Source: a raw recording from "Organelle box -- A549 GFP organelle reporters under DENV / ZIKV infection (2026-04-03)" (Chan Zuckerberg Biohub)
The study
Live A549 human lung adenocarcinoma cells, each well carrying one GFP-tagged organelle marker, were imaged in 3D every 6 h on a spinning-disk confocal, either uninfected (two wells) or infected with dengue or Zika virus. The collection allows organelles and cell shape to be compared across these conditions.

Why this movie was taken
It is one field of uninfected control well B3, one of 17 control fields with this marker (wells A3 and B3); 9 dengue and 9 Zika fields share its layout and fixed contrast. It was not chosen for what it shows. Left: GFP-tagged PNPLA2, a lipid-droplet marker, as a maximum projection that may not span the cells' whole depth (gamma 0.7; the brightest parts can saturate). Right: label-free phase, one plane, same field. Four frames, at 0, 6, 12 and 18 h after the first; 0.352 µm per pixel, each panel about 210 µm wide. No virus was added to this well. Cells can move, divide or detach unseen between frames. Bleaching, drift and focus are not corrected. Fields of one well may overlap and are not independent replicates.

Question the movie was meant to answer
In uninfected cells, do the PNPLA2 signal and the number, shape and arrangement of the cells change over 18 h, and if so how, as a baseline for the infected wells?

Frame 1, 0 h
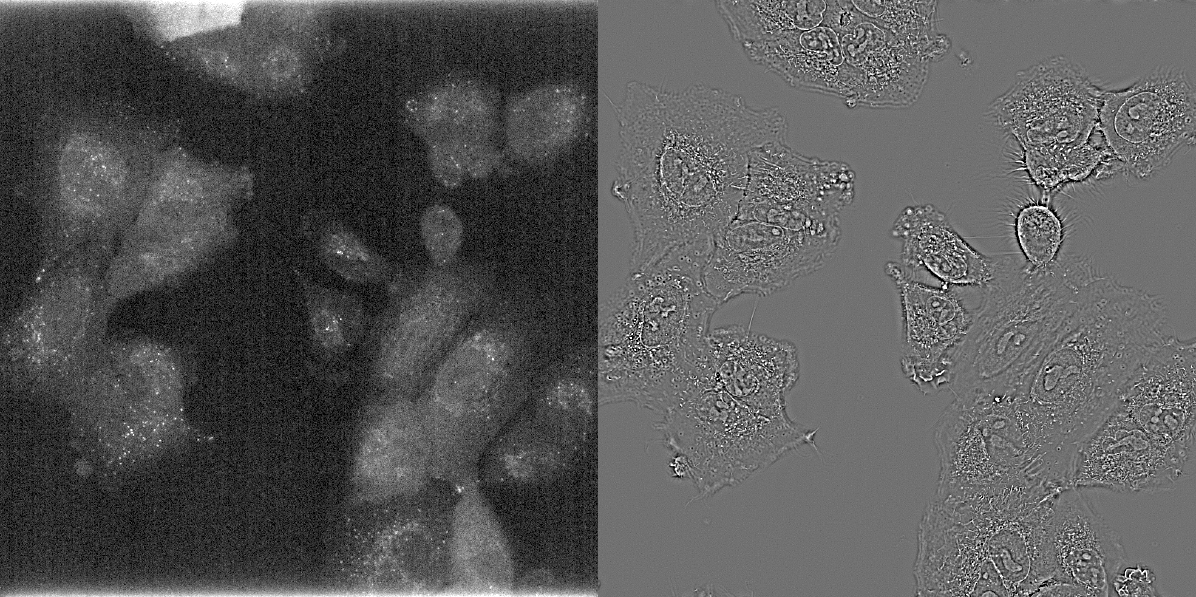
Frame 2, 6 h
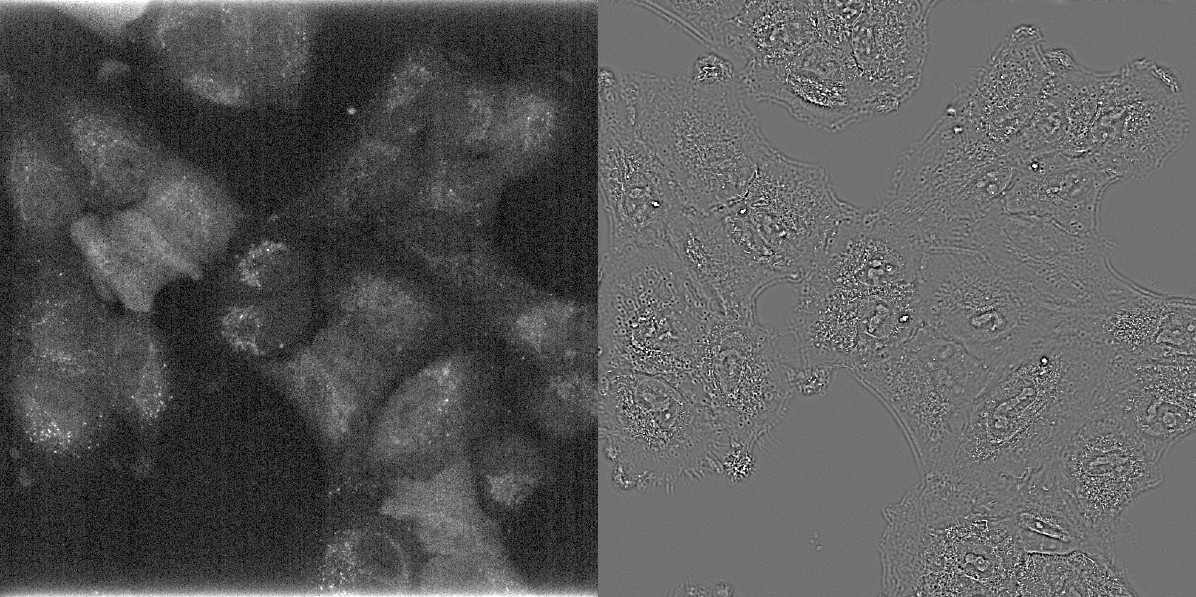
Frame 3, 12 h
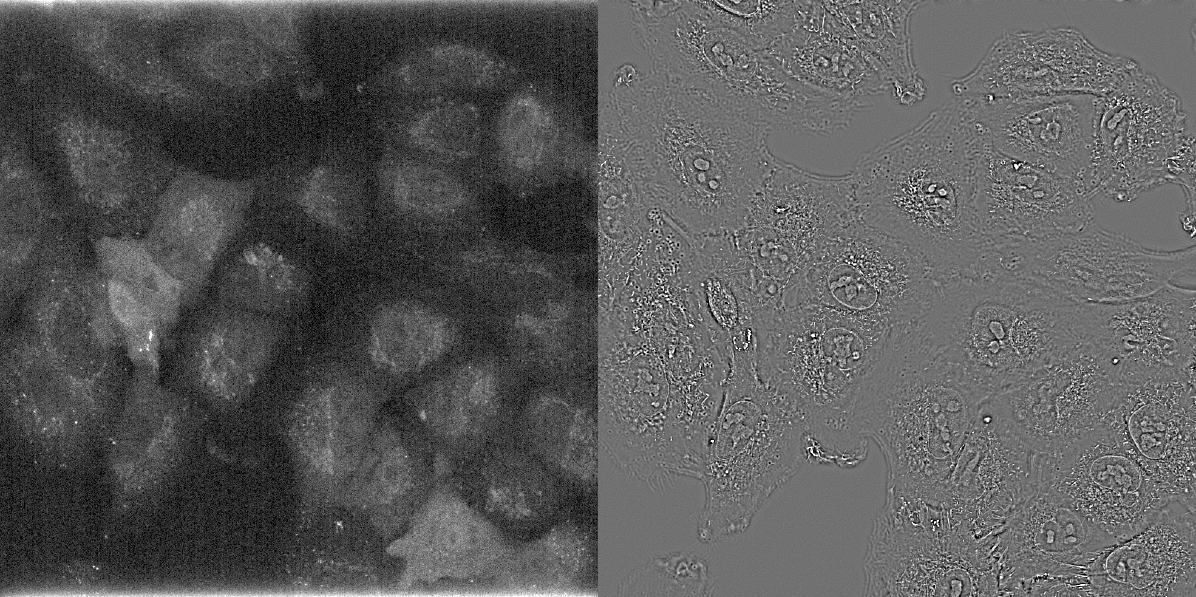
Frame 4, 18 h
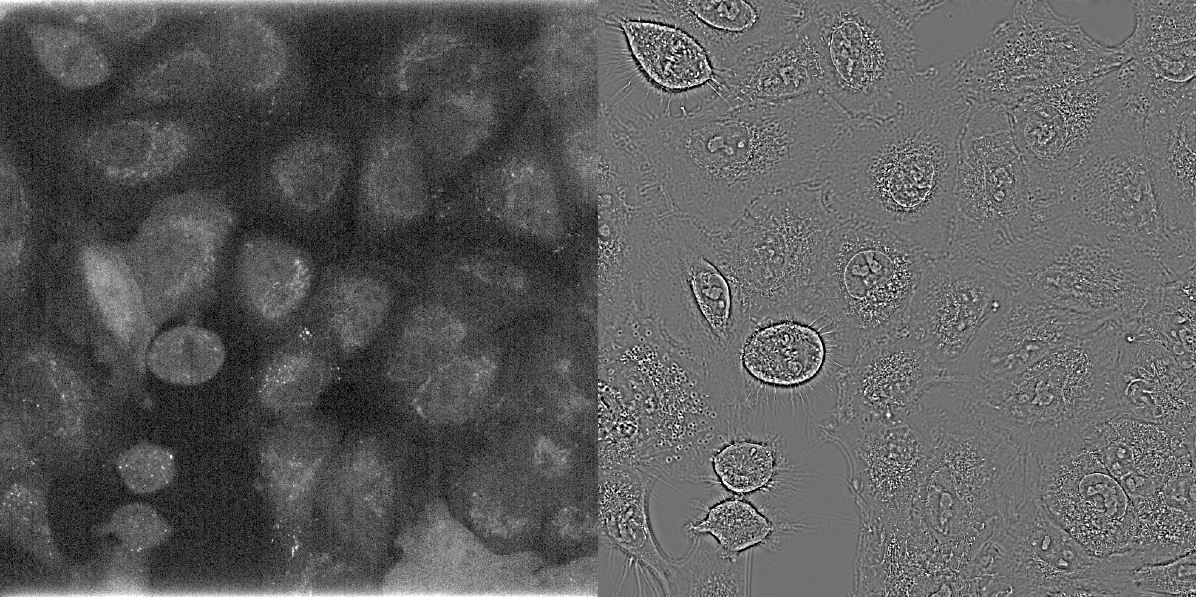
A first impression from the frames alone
Bright PNPLA2 puncta thin out in untreated cells while the diffuse pool holds. Frames show: bright puncta per cell-covered area fall by more than half, mainly by 12 h, while diffuse GFP stays level and the surviving lower-left puncta stay bright. Three other control fields also fall in density, less steeply, though in one the total number does not. Established: PNPLA2 exchanges between droplets and cytoplasm/ER, and droplet stores depend on feeding state and growth. Inference: growing cells consume stored lipid, or the enzyme leaves intact droplets. An uncorrected baseline drift could be mistaken for virus-driven lipid loss in the infected wells.

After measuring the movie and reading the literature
Lipase spots grow sparser as control cells multiply
In uninfected lung cancer cells the bright spots of a fat-droplet enzyme become about half as dense over 18 hours, mostly because the field fills with cells faster than spots are added and partly because the spots look slightly less sharp, and nothing here shows that fat is being consumed.

The tests that would decide the cause, a neutral-lipid dye in full-depth stacks and lipase inhibition, cannot be run on these projections. What follows separates what is seen from what is guessed.

PNPLA2 (ATGL) is the main lipase of lipid droplets. The first reader saw its bright spots thin out in untreated A549 cells while the diffuse glow held. That is right. Spot density falls from 10.5 to 5.0 per 1000 um2 by 12 h and stays there, a ratio of about 0.5 with an interval well below 1. Diffuse GFP is level, injected spots are recovered equally, and spots left in the lower left keep their contrast.

Half of this fall, on a log scale, is simply more cell-covered area: 59% rising to 86% of the field, while total spots fall only from 276 to 199. Cells are more numerous rather than flatter, by a rough count of nuclei. About a fifth is sharpness: spots widen slightly, and blurring the first frame to the same width removes 14% of them. About a quarter remains as a fall in total spots. So the projection contributes but does not produce the effect alone; two controls keep their spot width and still fall by point estimate.

Density drops in 3 of 3 other controls, but only one of them clearly. Spots per nucleus fall in 4 of 4 controls by rough, unblinded counts. One control shows a 36% net loss of spots after blur matching, while another gains spots. Cells therefore carry fewer visible fine spots as the field fills in, but whether they burn droplets, fail to make new ones, merge them or lose the label is untested. Phase granules, which coincide with GFP spots, are level in this field and denser in the five others at 18 h. That leans against lipid loss, weakly: granules are unspecific, from one plane, and the stricter counts in this movie dip at 6 and 12 h. Coarser GFP structures do not decline either.

The dengue and Zika fields fall by similar factors, 0.58 and 0.52. This supports the reader's practical warning that a fall in PNPLA2 spots cannot be credited to virus without this baseline. One field per virus does not test for a viral effect.

No paper was found for the dataset. The nearest opened work shows that A549 droplets support growth; another shows that A549 lipid metabolism shifts with culture time and density. Only the live PNPLA2 baseline is left as new: a useful caution, modest biology.

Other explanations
1. Stored lipid consumed by growing cells, a net loss (about 18%). For: spots per nucleus fall in 4 of 4 controls by rough count; net spot loss in A3_4 survives blur matching. Against: total spots rise in A3_3; low-threshold phase granules, which coincide with GFP spots, do not thin by 18 h in 6 of 6 movies. Granules are unspecific and one plane, and in main stricter granule counts do dip (45 to 33 at 12 h, 40 at 18 h).
2. The enzyme leaves intact droplets (about 10%). For: diffuse GFP holds, granules remain. Against: nothing direct; the diffuse pool is too large for its level to be a test.
3. Focus, projection depth or taller cells alone (about 8%). For: width rises in main, A3_4, dengue and Zika at 18 h; only fine spots are lost in main. Against: matched blur explains about a fifth of the log fall in main and almost none in B3_6 and A3_3.
4. Fine spots merging into larger structures (about 3%). For: coarse counts rise in main (85 to 121). Against: coarse counts have a large dark-spot background and cells rose too.
5. Bleaching alone (about 1%). Diffuse GFP at 18 h is at or above the start in 4 of 4 controls, with dips at 6-12 h in main and 6 h in A3_3. It falls in the Zika field (175 to 134).
Virus cannot cause it in the control wells.

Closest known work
Nearest opened: PMC9604479 (passages). A549 cells hold lipid droplets in ordinary medium, and depleting them with DGAT inhibitors slows growth. Same line; fixed Oil Red O, no untreated 18 h course seen in the passages, no PNPLA2 imaging. What is left as new is only the live 18 h PNPLA2 spot baseline.
PMC13116223 (opened, passages): A549 lipid metabolism changes with culture time and density, which it says are tied together. Same line and same confound; days to 25 days, secretion and phospholipids.
PMC3669214 (opened, passages): PNPLA-family proteins have droplet and cytoplasmic pools; GFP-ATGL associates with droplets. HeLa, oleate, fixed.
PMC11721518 (opened, passages): GFP-ATGL on droplets in fed and starved U2OS cells depends on DFCP1. Knockout after oleate loading.
PMC6989686 (opened, passages): ATGL moves onto droplets on fasting signals through PEX5. Opposite direction, mainly adipocytes and worms.
PMC11166935 (abstract only): label-free droplets in SARS-CoV-2 infection.

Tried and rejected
Noise or background hiding spots: flat injection recovery. False positives: dark spots 8-21 against 192-297 in main; less clean in A3_4 (72-95 against 272-429). Mask choice: three thresholds give the same ratios. Spots vanishing as colony edges close: density at 0 h is lowest within 12 um of free space. Blur as the whole cause: matched-blur simulation, noise restored, eight repeats per level. Spreading as the whole dilution term: dropped after area per nucleus came out about constant. Gaussian fits of the 60 brightest spots failed in several frames and were replaced by fixed-contrast stacks. GFP spots not being cell granules: local phase peak at spots, cross-correlation 0.08-0.19 at 0-1 px offset in 4 controls. Not possible: 3D focus scoring, tracking through 6 h gaps, all 17 control fields.

